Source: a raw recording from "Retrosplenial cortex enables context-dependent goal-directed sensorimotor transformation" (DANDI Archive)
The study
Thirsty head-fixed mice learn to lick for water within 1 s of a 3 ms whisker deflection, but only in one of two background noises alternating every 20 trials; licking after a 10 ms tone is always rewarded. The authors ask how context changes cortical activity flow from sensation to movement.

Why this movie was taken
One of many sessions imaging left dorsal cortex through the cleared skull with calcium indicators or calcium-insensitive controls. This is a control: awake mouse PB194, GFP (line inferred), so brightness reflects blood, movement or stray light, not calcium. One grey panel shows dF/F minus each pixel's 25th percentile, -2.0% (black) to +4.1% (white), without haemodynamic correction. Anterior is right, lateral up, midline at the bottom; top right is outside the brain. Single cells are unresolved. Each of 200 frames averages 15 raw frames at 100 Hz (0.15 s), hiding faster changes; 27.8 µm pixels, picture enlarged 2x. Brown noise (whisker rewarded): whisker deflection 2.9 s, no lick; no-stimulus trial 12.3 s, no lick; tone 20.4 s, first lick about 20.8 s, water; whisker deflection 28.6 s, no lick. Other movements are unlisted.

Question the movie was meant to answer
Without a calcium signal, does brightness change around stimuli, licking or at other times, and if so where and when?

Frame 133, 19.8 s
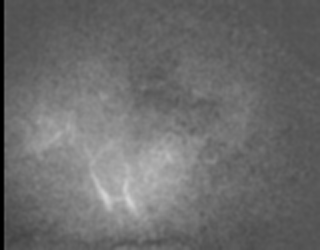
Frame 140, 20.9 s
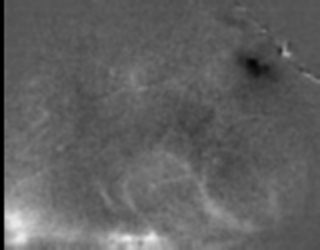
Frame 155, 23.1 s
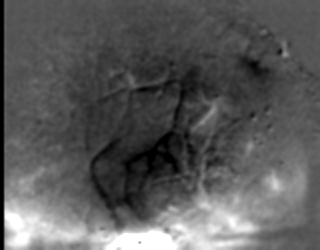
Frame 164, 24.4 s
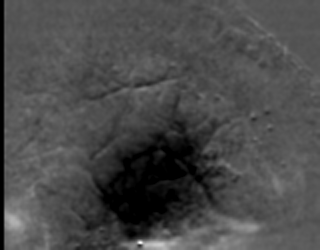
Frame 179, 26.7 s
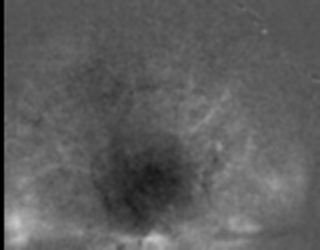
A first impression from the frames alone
Surface vessels darken about 2 s before the tissue between them merges into one dark patch. Frames: vessels that were bright at 19.8-20.4 s are dark by 21.3 s. At 22.1-23.1 s the network is crisp with lighter tissue in its meshes, by 23.9 s the meshes are largely filled, and by 25.5 s the dimming is a rounded patch with little vessel detail. Established: more haemoglobin lowers fluorescence, and pial arteries can dilate before downstream volume changes. Inference: an arterial-then-parenchymal sequence is visible in one uncorrected widefield trial. Filling by about 23.6 s was abrupt, so movement or venous pressure may gate the second stage.

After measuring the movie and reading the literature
Vessels and tissue darken together after licking
After a thirsty mouse licks, its brain-surface vessels and the tissue between them both darken within about a second, and the apparent two-second gap between them in this recording comes mostly from a field-wide brightening, a shift of the imaged surface and the display's black limit, leaving at most a lead of a few tenths of a second.

The boldest claim, that surface vessels lead tissue by two seconds, fails: 0 of 4 testable lick events in two GFP mice show it by half-fall time. What remains is that a vessel network darkens after all four licks, with tissue dimming overlapping or slightly later.

In this movie the mouse hears a tone and licks at 20.8 s. A branching network turns dark, then the medial tissue becomes one patch. Against neighbouring tissue, vessels go from slightly bright to clearly dark between 20.85 and 21.6 s. Until 23.4 s the network stays largely in register and its pattern changes in strength more than position, although a focus change could also do that.

Tissue does not wait. It is already dimming relative to its surround from 19.8 s, before the lick, and loses more than another 1% by 22.05 s, before any tissue clipping. The apparent pause is a field-wide brightening, and the abrupt filling at 23.55 s is a field-wide drop. Vessel detail then disappears because vessel pixels reach the black limit and because the imaged surface shifts or refocuses at 23.4-24.0 s.

With the surround removed, tissue trails by 0.64 s here (0.45-0.74), 0.07 s in another session of this mouse, and 0.28 and 0.29 s in a second mouse. Only two of four leads exceed one frame for every mask, and both have heavily clipped tissue; the one event without tissue clipping has a range crossing zero. A late-phase criterion gives about 1.8 s here, inside the contaminated period.

Specificity is mixed. Two dips in this movie dim tissue without vessel darkening, but the other session shows vessel darkening with no listed lick.

Processing matters: the black limit flattens minima, 0.15 s averaging hides short leads, smoothing and scatter through skull mix vessel and tissue light, and one 30 s excerpt cannot estimate frequency. Together with the shift these can produce the two-stage look; they are less able to produce the initial vessel reversal.

Best reading (inference): movement-linked hyperaemia with overlapping vessel and tissue filling. The nearest opened paper reports artery-led haemoglobin increase after early venous loss at locomotion (PMC11931294); haemodynamic occlusion of GFP is established (PMC12119086), and cortical onsets overlap (PMC8270975). Vessel identity, mechanism and cause by licking are untested. I found no report of it in the source paper. Its value is a caution about uncorrected post-lick signals.

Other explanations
R1. Movement or focus shift creates the vessel contrast: about 20% as sole cause of the first darkening, about 65% as main cause of the sharp loss of vessel detail at 23.5-24 s. For: motion index doubles at 20.55-20.70 s, before the first lick; bright/dark edge pairs; pattern switch. Against: from 21.3 to 23.4 s most windows stay registered within about 0.5 pixel (exceptions at 21.9-22.2 s in hook and lateral windows, up to 1.2), and gradients explain 0-3% of the pattern (hook 15% at 22.05 s) against 38-90% for amplitude. The template came from overlapping frames, which favours amplitude; an axial focus change would also scale amplitude and is not excluded. No camera-motion trace was available.
R2. Display clipping alone makes the patch fill: about 5%; a real contributor.
R3. A true 2 s arterial-to-parenchymal gap: about 5%. Only the late 75% criterion supports it; 0 of 4 by half-fall.
R4. The darkened vessels are veins: about 15% for the central tree, about 40% for the hook, which reaches the midline. Not testable here.
R5. Tissue leads or is simultaneous: about 45% that there is no true vessel lead. For: pre-lick dimming in the main movie, 25% criterion in rec_16214232 has tissue first (0.29 against 0.36 s), range crossing zero in PB193.

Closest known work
Nearest: PMC11931294 (opened): awake mice at locomotion; early haemoglobin fall in draining and meningeal veins, then a rise largest in the pial artery (peak 3.13 s artery, 3.19 s vein). Same: order of vessel types, midline vessels opposite in sign. Differs: locomotion, reflectance spectroscopy, no artery-against-mesh lag in the passages read.
PMC12119086 (opened): GFP two-photon and widefield changes from haemodynamic occlusion; vessel area predicts apparent GFP brightness; licking named as a source of brain motion. Same: mechanism. Differs: locomotion and visual events, no vessel-then-tissue map in the passages read.
PMC8270975 (opened): cortical arteriole and capillary onsets overlap and vary between networks, which argues against a fixed surface-first sequence.
PMC7481125 (not opened; abstract): retrograde dilation of pial arteries.
Left as new: only an illustration of these in four uncorrected GFP lick events.

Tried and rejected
First vessel mask (broad threshold) gave nearly no vessel-mesh difference (-0.05 to -0.1%), a result against the claim; it covered unresolved tissue and was replaced by ridge centrelines with flanks. Masks were drawn from frames where vessels are dark, which favours finding vessel darkening there. Raw-brightness lag was not used as the main measure because of the wave at 22.2-22.8 s. Shifts after 24 s were rejected: correlations near zero. The corner motion index is uninformative in rec_16214232. PB201 was dropped for movement. The by-eye GCaMP event is not used as support. My earlier statement that lick bouts, unlike non-lick dips, recruit vessels was withdrawn because of the rec_16214232 event at about 4-6 s.
Not run: shifted-skeleton null for the lag, lags at 100 Hz on unclipped raw data, and quantified non-lick events in the other movies; few calls remained. Not possible here: vessel identity, diameter, body-motion alignment.

